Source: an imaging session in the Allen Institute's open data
# Motor cortex neurons that follow the reward they are meant to earn

In one hour, three neurons in a mouse's motor cortex were each given control of a water spout. The first two looked like instant successes, earning water on 20 of 21 trials against a lenient bar. When the bar was raised they earned it on 5 of 78 and fell almost quiet. Both turned out to be cells that fire during drinking, so most of their apparent vigour came with water already won. The third neuron had little to do with drinking. It held the spout for 35 minutes and, after a lively first three, was no more active than before.

This is a session without detectable learning, in a task that mice often learn within minutes. It shows what the upper layers of motor cortex do while no control is being acquired. They tend to pass through an ordered sequence during a drink, they register single sub-millimetre movements of the spout, and they contain neighbours with very different access to those signals.

## The circuit and the task

Layer 2/3 of primary motor cortex combines sensory input with signals about the animal's own movements, and feeds the deeper layers that send commands out of the cortex. A brain-computer interface tests how flexible this circuit is by making reward depend on one cell. Daie and colleagues (2026, preprint) found in this task that the chosen neuron's activity rose about 2.2-fold within 40 trials, while most of its neighbours changed little.

Here a 16-week-old female mouse sat head-fixed in a tube. Twenty hand-picked cells, 125 micrometres deep, were imaged about 19 times a second. The mouse expressed the red calcium indicator jRGECO1a, the presumed source of these signals, under the Thy1 promoter, which labels pyramidal neurons (Dana and colleagues, 2018). Activity is given as the percentage by which a cell's fluorescence exceeded its resting level. A burst is a brief rise of about 40% or more.

Each trial began with the spout withdrawing and a sound cue. Whenever the controlling neuron's fluorescence exceeded a threshold, the spout advanced in steps of 0.68 mm, faster the brighter the cell. Nine steps within ten seconds brought it to the position where a lick released water. After a reward, the next trial waited until the neuron had dipped below threshold for a fifth of a second. I call the three controlling neurons A, B and C, in the order they were used.

Their control was real. The recorded fluorescence of the controlling neuron, passed through a simulation of the spout, predicts the outcome of 277 of the 283 trials. The mouse was also willing. It collected all 53 rewards offered, with a median delay of 0.13 seconds.

## Two neurons owed most of their activity to drinking

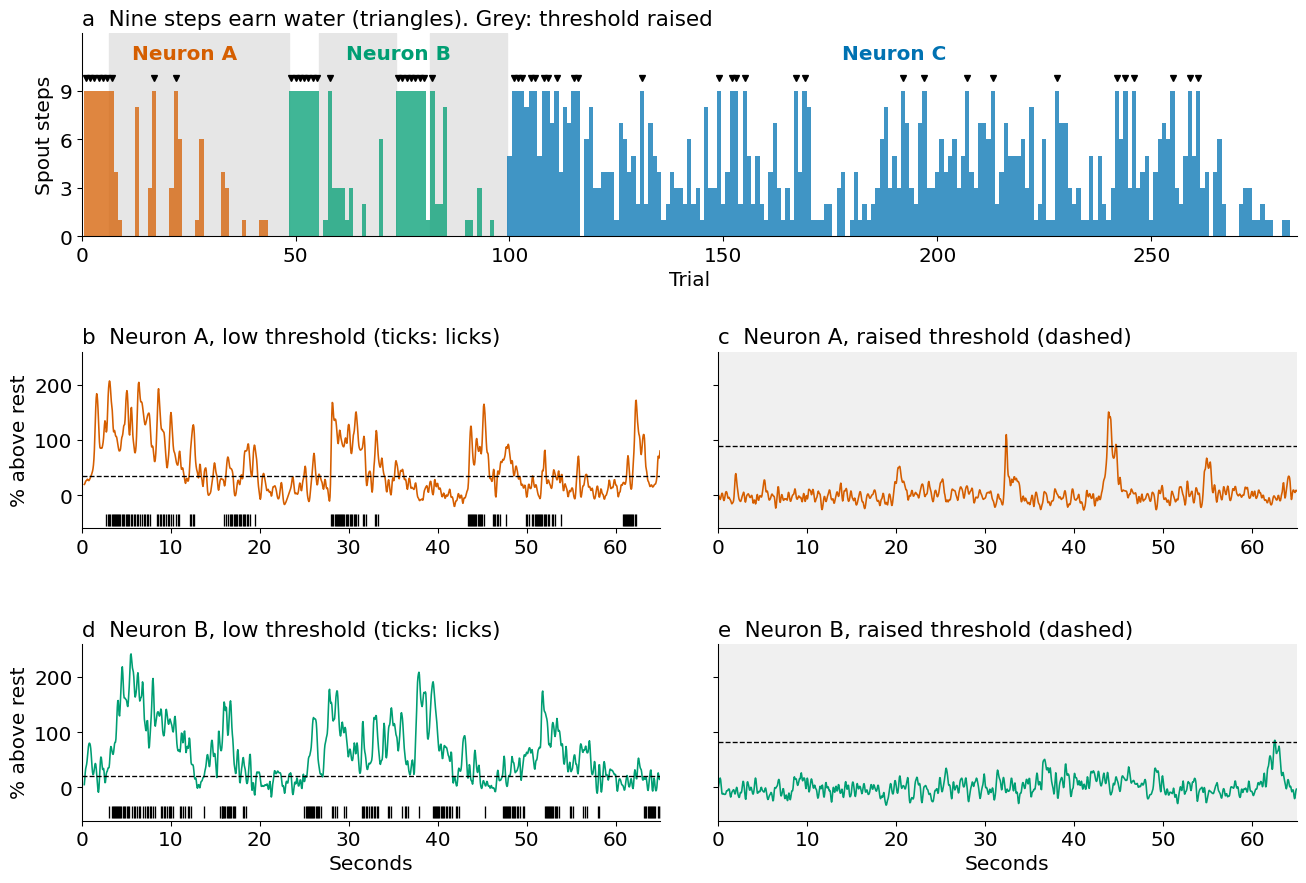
Neuron A began with a threshold 35% above rest and won all 6 trials. With the threshold at 89%, it won 3 of 42. Neuron B went through the same reversal twice. It won 7 of 7 at a threshold of 34% and then 1 of 18 at 72%. It recovered to 7 of 8 at 20%, and fell back to 1 of 18 at 83%. Each low-threshold run lasted only about a minute.

A higher bar should mean fewer wins, but the neurons themselves also changed, and in the wrong direction. A's mean activity fell from 49% to 6% above rest, and B's from 48% to 5%.

What they had lost was mostly the drinking. Around licks, both cells were about as active as ever: A averaged 61% under the low threshold and 55% under the high one, and B averaged 56% and 52%. But the share of time spent in or near licking dropped from roughly three quarters to about a twentieth. Their earlier activity, drinking included, would have cleared the raised thresholds in 57 to 84% of ten-second stretches. Their activity between bouts of licking would have cleared them in none.

Drinking could also feed the next trial, through a loop that runs through the animal's mouth. B stays active for about three seconds after water arrives. The next trial could start after 2.8 seconds, although B sometimes held it up for as long as 13. Later in the session, when B controlled nothing, it was still 46% above rest at the start of trials that followed a reward, against 5% after a miss. While B was in control, a brief dip released the next trial, and its returning activity could pull the spout straight back. In 7 of its 14 low-threshold wins, the spout arrived within 1.3 seconds of the cue. A, whose response fades sooner, needed at least 2.5 seconds at its low threshold. No chain of wins formed at the raised thresholds, where all five were followed by a miss.

The loop made wins faster, but was probably not needed for them. The low thresholds were so lenient that activity between bouts of licking, about a minute of it in all, would have cleared them in over 90% of stretches. Even the quiet versions of A and B would have won 39 of 78 trials. Both cells were more active between licks when rewards were frequent, which may reflect arousal. But neither showed any sign of being singled out. Under high thresholds, A burst 4.4 times a minute when it was in control and 5.5 times when it was not. For B the rates were 3.3 and 4.8.

## Drinking unfolds as a sequence

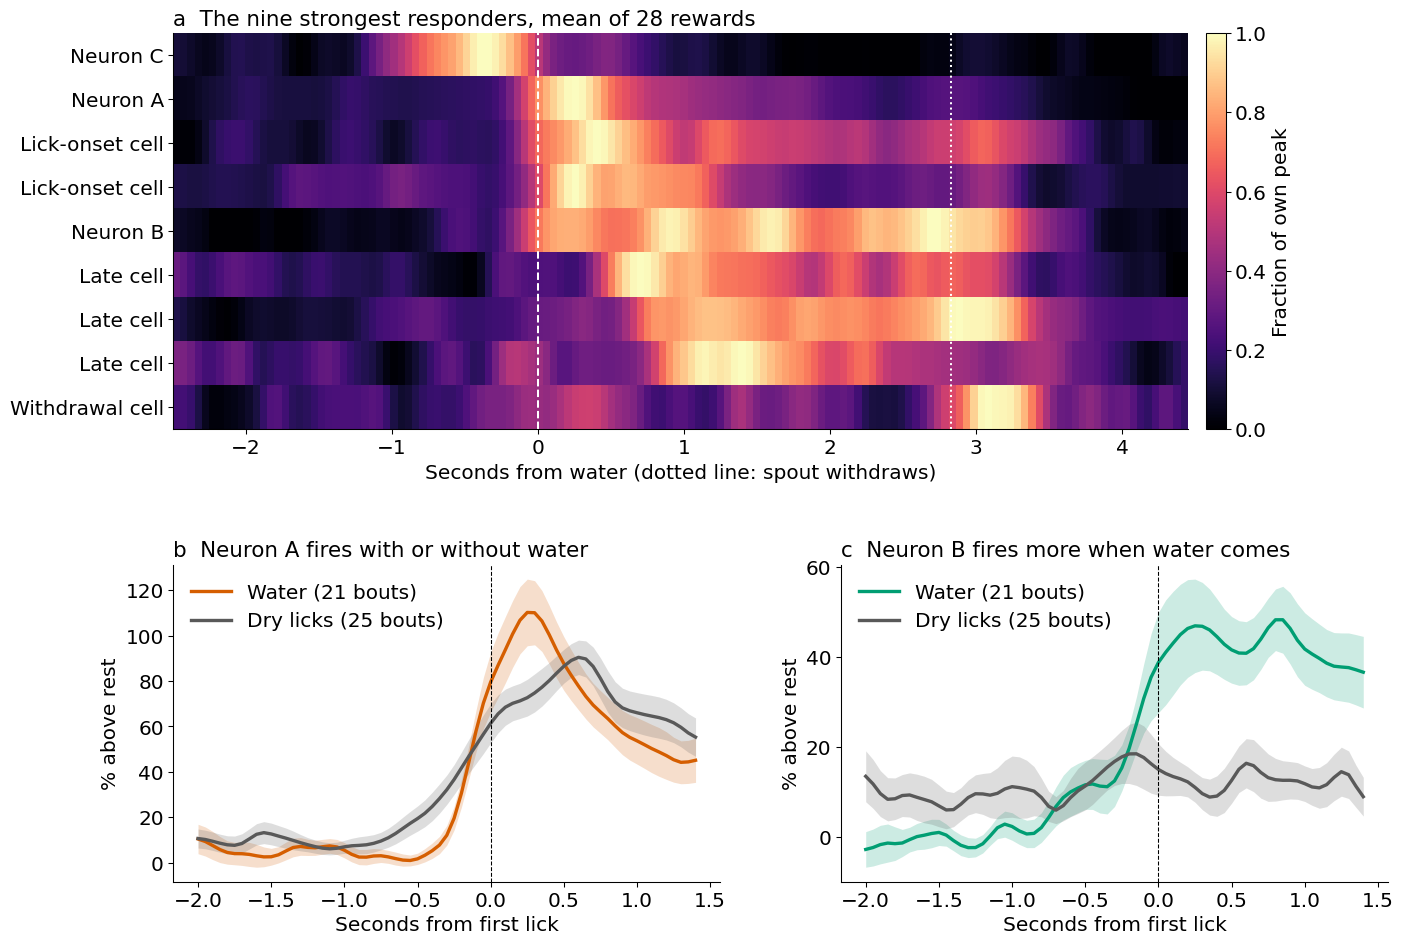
The 28 rewards earned by neuron C show what the other cells do when nothing depends on them. Fifteen of the 20 cells were brighter during drinking than expected by chance, although only nine rose clearly above their level a few seconds earlier. Seven responded strongly, averaging 18 to 51% over the bout, and I call these the drinking cells.

On average they came on in two waves. Four, including A and B, reached half their peak within about 0.15 seconds of the lick that released water. A gave the largest response in the field, peaking at 111% and then fading while the mouse was still licking. B held a plateau. Three late cells reached half their peak 0.5, 0.6 and 0.8 seconds after the water. Finally, one small structure, possibly a dendrite, responded when the spout withdrew. It reached 46% at withdrawals that followed a drink, against 6% at those that followed a miss.

Which cells responded was more stable than when. Across the 25 earlier rewards, earned by A and B, the cells had nearly the same relative response sizes (correlation 0.96). A and its two lick-onset partners peaked before the late cells in 23 of C's 28 drinks. In the earlier drinks they still led on average, but in only 14 of the 24 that were fully recorded, and B rose with the late wave.

Movement of the brain does not account for the sequence. The tissue shifted by a median of 1.1 micrometres during licking and 0.4 at rest. Shifts of that size predict less than a tenth of the response of A or B, though up to a third in one late cell.

Lick-related neurons are known to be common in mouse motor cortex (Ottenheimer and colleagues, 2023). The two waves may reflect different inputs, one tied to starting a bout and another to sustaining it or swallowing. Without a record of the face and limbs, that division remains a guess.

## Dry licks separate neuron A from neuron B

The mouse sometimes reached the spout before it had fully arrived, usually one to three steps short, and so licked without getting water. Neuron A responded strongly both to these 25 dry starts and to 21 immediately rewarded ones. It stood 71% and 96% above rest respectively, a difference within trial-to-trial variation. Its two lick-onset partners behaved similarly. These cells appear to signal the act of licking, or a movement that accompanies it, whatever it yields. The three late cells were more selective, reaching 35% after rewarded starts and 18% after dry ones.

Neuron B stood 43% above rest on rewarded starts and only 12% on dry ones. It is tempting to call B a reward cell, but two observations argue against that. The difference was already present at first contact, before the water could plausibly have been tasted. Dry bouts were also weaker, with about four licks in the first 1.2 seconds against ten. Among the more vigorous dry bouts the gap narrowed a little, though most of it remained. B may instead reflect the full arrival of the spout, or the posture of a mouse committed to drinking.

So two cells that failed in the same way carry different signals. What they share is that both become most active once the spout is already within reach, when at most a few steps are left to earn.

## Neuron C leads the reward because it is wired to the spout

Neuron C sits at the head of the sequence, reaching half its peak about 0.9 seconds before water. Seen alone, it would pass for a cell that plans licking or anticipates reward. Yet before it was connected to the spout, it averaged only 5% above rest just ahead of rewards. Once connected, it averaged 45%. Its lead is created by the apparatus, which delivers water after the cell happens to fire.

C was only loosely tied to the drinking cells. Away from licking, its correlation with them averaged 0.07, against 0.20 among the drinking cells themselves, and much of both figures came from a fluctuation shared by the whole field. When a burst in C was followed by licking, the drinking cells rose by 37% about a second later. When the mouse did not lick, they rose by 8%. After bursts that occurred before C was connected, they rose by 2%.

The strong influence of C on its neighbours therefore appears to travel outside the brain, from cell to motor to spout and back through the senses and the tongue. These data give no sign of a strong local connection, although calcium imaging would miss a weak one.

## The cortex registers single steps of the spout

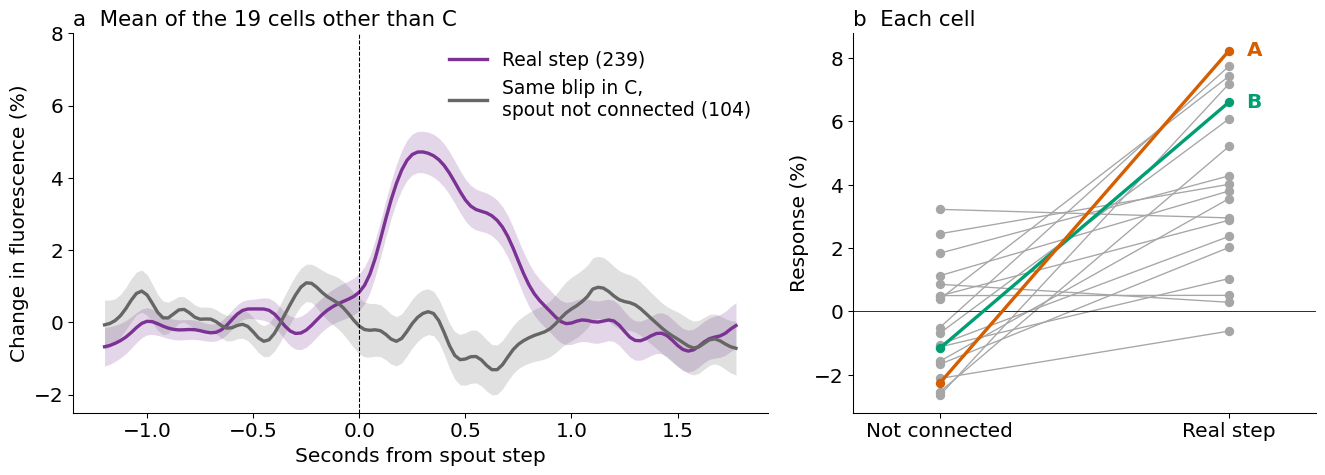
The spout often took one isolated step on a small blip in C's signal, with no burst and no licking nearby. These 239 steps act as nearly random probes of the circuit. After a step, the other 19 cells brightened by an average of 4.0% (standard error 0.5) for a little over half a second. Thirteen responded reliably, including A at 8% and B at 7%.

The blips themselves did not cause this. Earlier in the session, 104 equivalent blips occurred while C was disconnected, and the other cells did not respond (−0.3%, standard error 0.6). Brain displacement after a step was no larger than before it. The response also persisted, at 4.5%, 4.0% and 3.4% across successive thirds of the steps, even though a lone step brought no water.

The start of a trial produced a similar brief response, significant in 10 of the 20 cells and averaging 3.8% across all of them. Neuron C responded to neither event. It stood at 0.6% after a step and rose by 1.0% at trial start, both indistinguishable from zero.

In the published version of this task, a pole on the spout lets the mouse feel its approach with the whiskers. Touch, the sound of the motor, or a small orienting movement could each explain the step response. Because it is small and widespread, part of it may come from axons and dendrites surrounding the cell bodies. Either way, news of the spout's movement reached this patch of cortex. It visibly excited the two neurons that had lost control, and not the one that held it.

## Neuron C did not learn

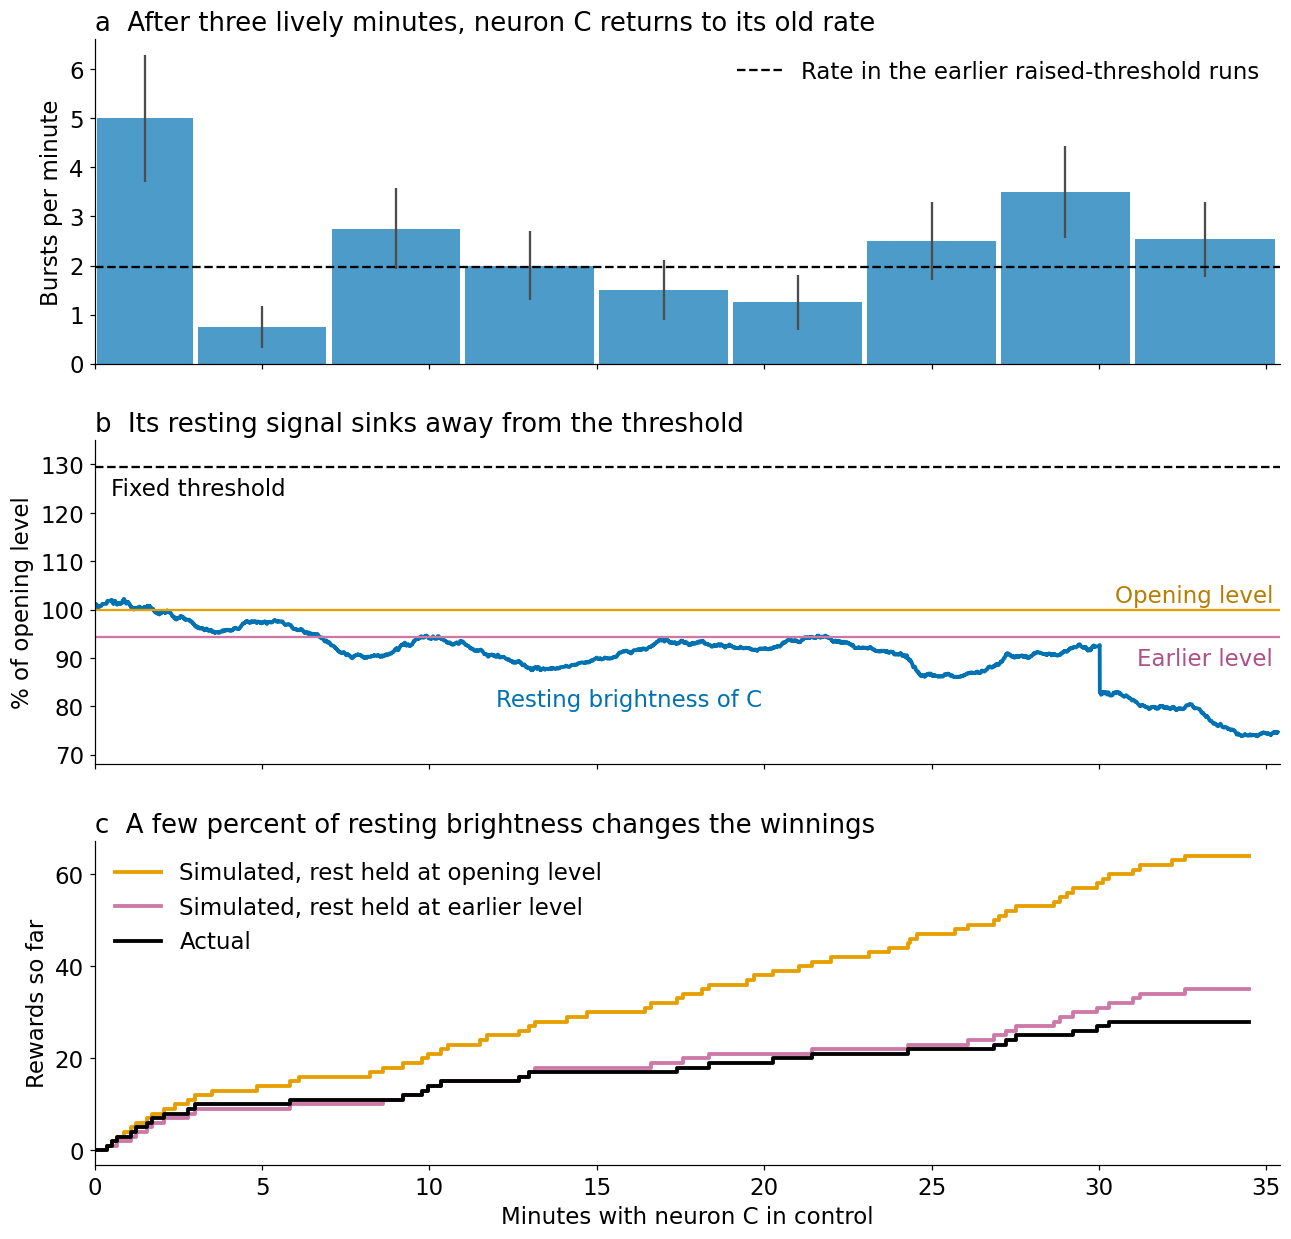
C won 28 of 184 trials, and it did best at the start. It won 10 of the first 18 trials and only 18 of the remaining 166. It burst 5.0 times a minute during the first three minutes and about twice a minute afterwards. During the earlier high-threshold runs, when it controlled nothing, it had also burst about twice a minute. A slight late recovery, from 1.7 to 2.3 bursts a minute, was within chance.

Nor was there any sign that C learned when to fire, although with trials filling 84% of the time, timing had little to offer. Its activity, slid to random positions relative to the trials, would have earned 30 rewards on average (95% range 24 to 37). The real 28 is what a cell indifferent to the task would collect.

One result does resemble reinforcement. In the half minute after a reward, C burst 3.2 times a minute, against 2.1 expected by chance. But it burst just as often in the half minute before a reward, at 3.4 times a minute. It had also run at 4.9 a minute during the richly rewarded runs of A and B, much as in its own opening minutes. The simpler reading is that C drifts through more and less active spells, perhaps with arousal, and that rewards coincide with the active ones.

## Noise and dimming blurred the lesson

C's bursts did matter, since 27 of its 28 wins contained one, against about a fifth of its misses. Yet only 35% of the spout's steps fell near a burst. The cell's signal fluctuated from frame to frame by about 20% of its resting level, and the threshold began only 30% above rest. Measurement noise of that size would by itself move the spout 2.1 steps per trial, about half of the 4.3 observed, while almost never completing the journey. A typical win was therefore a real burst added to a head start supplied by noise.

That head start shrank. C's resting fluorescence sank by about 9% over the first ten to twenty minutes while the threshold stayed fixed. The field had also dimmed during earlier runs and recovered in the pauses, so this could be a reversible fading of the indicator or a settling of background activity. At 30 minutes, the whole field abruptly dimmed by a further 10%. Bright and faint cells lost similar absolute amounts, which suggests that this drop arose in background light or electronics and not in the brain. By the final trials the threshold stood 64% above rest, and the steps expected from noise had fallen from 4.6 per trial to 0.4.

Small differences in resting brightness counted for a great deal. Held at its unusually bright opening level, C would have earned about 65 rewards with the same activity, instead of 28. Held at its level in the earlier high-threshold runs, only 6% dimmer, it would have earned about 35. The abrupt drop came so late that it cost only about one. These estimates assume that the mouse would have behaved no differently. The decline in performance thus had two sources: the cell burst less after the opening minutes, and each burst bought less.

## What the session suggests

The measurements show that success in a neural interface can arise with no sign of learned control. A and B were carried by lenient thresholds, and B was hurried along by its own drinking response. C was carried by its ordinary bursts, topped up by noise. For cells like A and B, activity measured while rewards are flowing overstates what they will produce when rewards stop.

Why learning failed is a matter of conjecture. Daie and colleagues link rapid learning to local changes in connectivity that steer preparatory activity towards the controlling neuron. Any such process needs feedback that distinguishes useful activity from the rest. Here the circuit responded to the spout's steps, but most steps did not mark a burst in C. Rewards came less than once a minute, and the controlling neuron had already changed twice. C's weak ties to the cue, the spout and the drinking cells may also have left few existing inputs to strengthen.

All of this comes from one session in one mouse, whose earlier training is unknown. The 20 cells were chosen by the experimenter, so their proportions are not a census, and five are small enough to be fragments of cells. The order of responses is more certain than their timing relative to behaviour, which could be off by about 0.3 seconds. Only licks that touched the spout were counted. There was no measure of pupil size or body movement, so arousal remains an inference. The mouse had also been injected with a virus carrying a calcium indicator for noradrenaline axons, but no identified axon signal was available to test that inference.

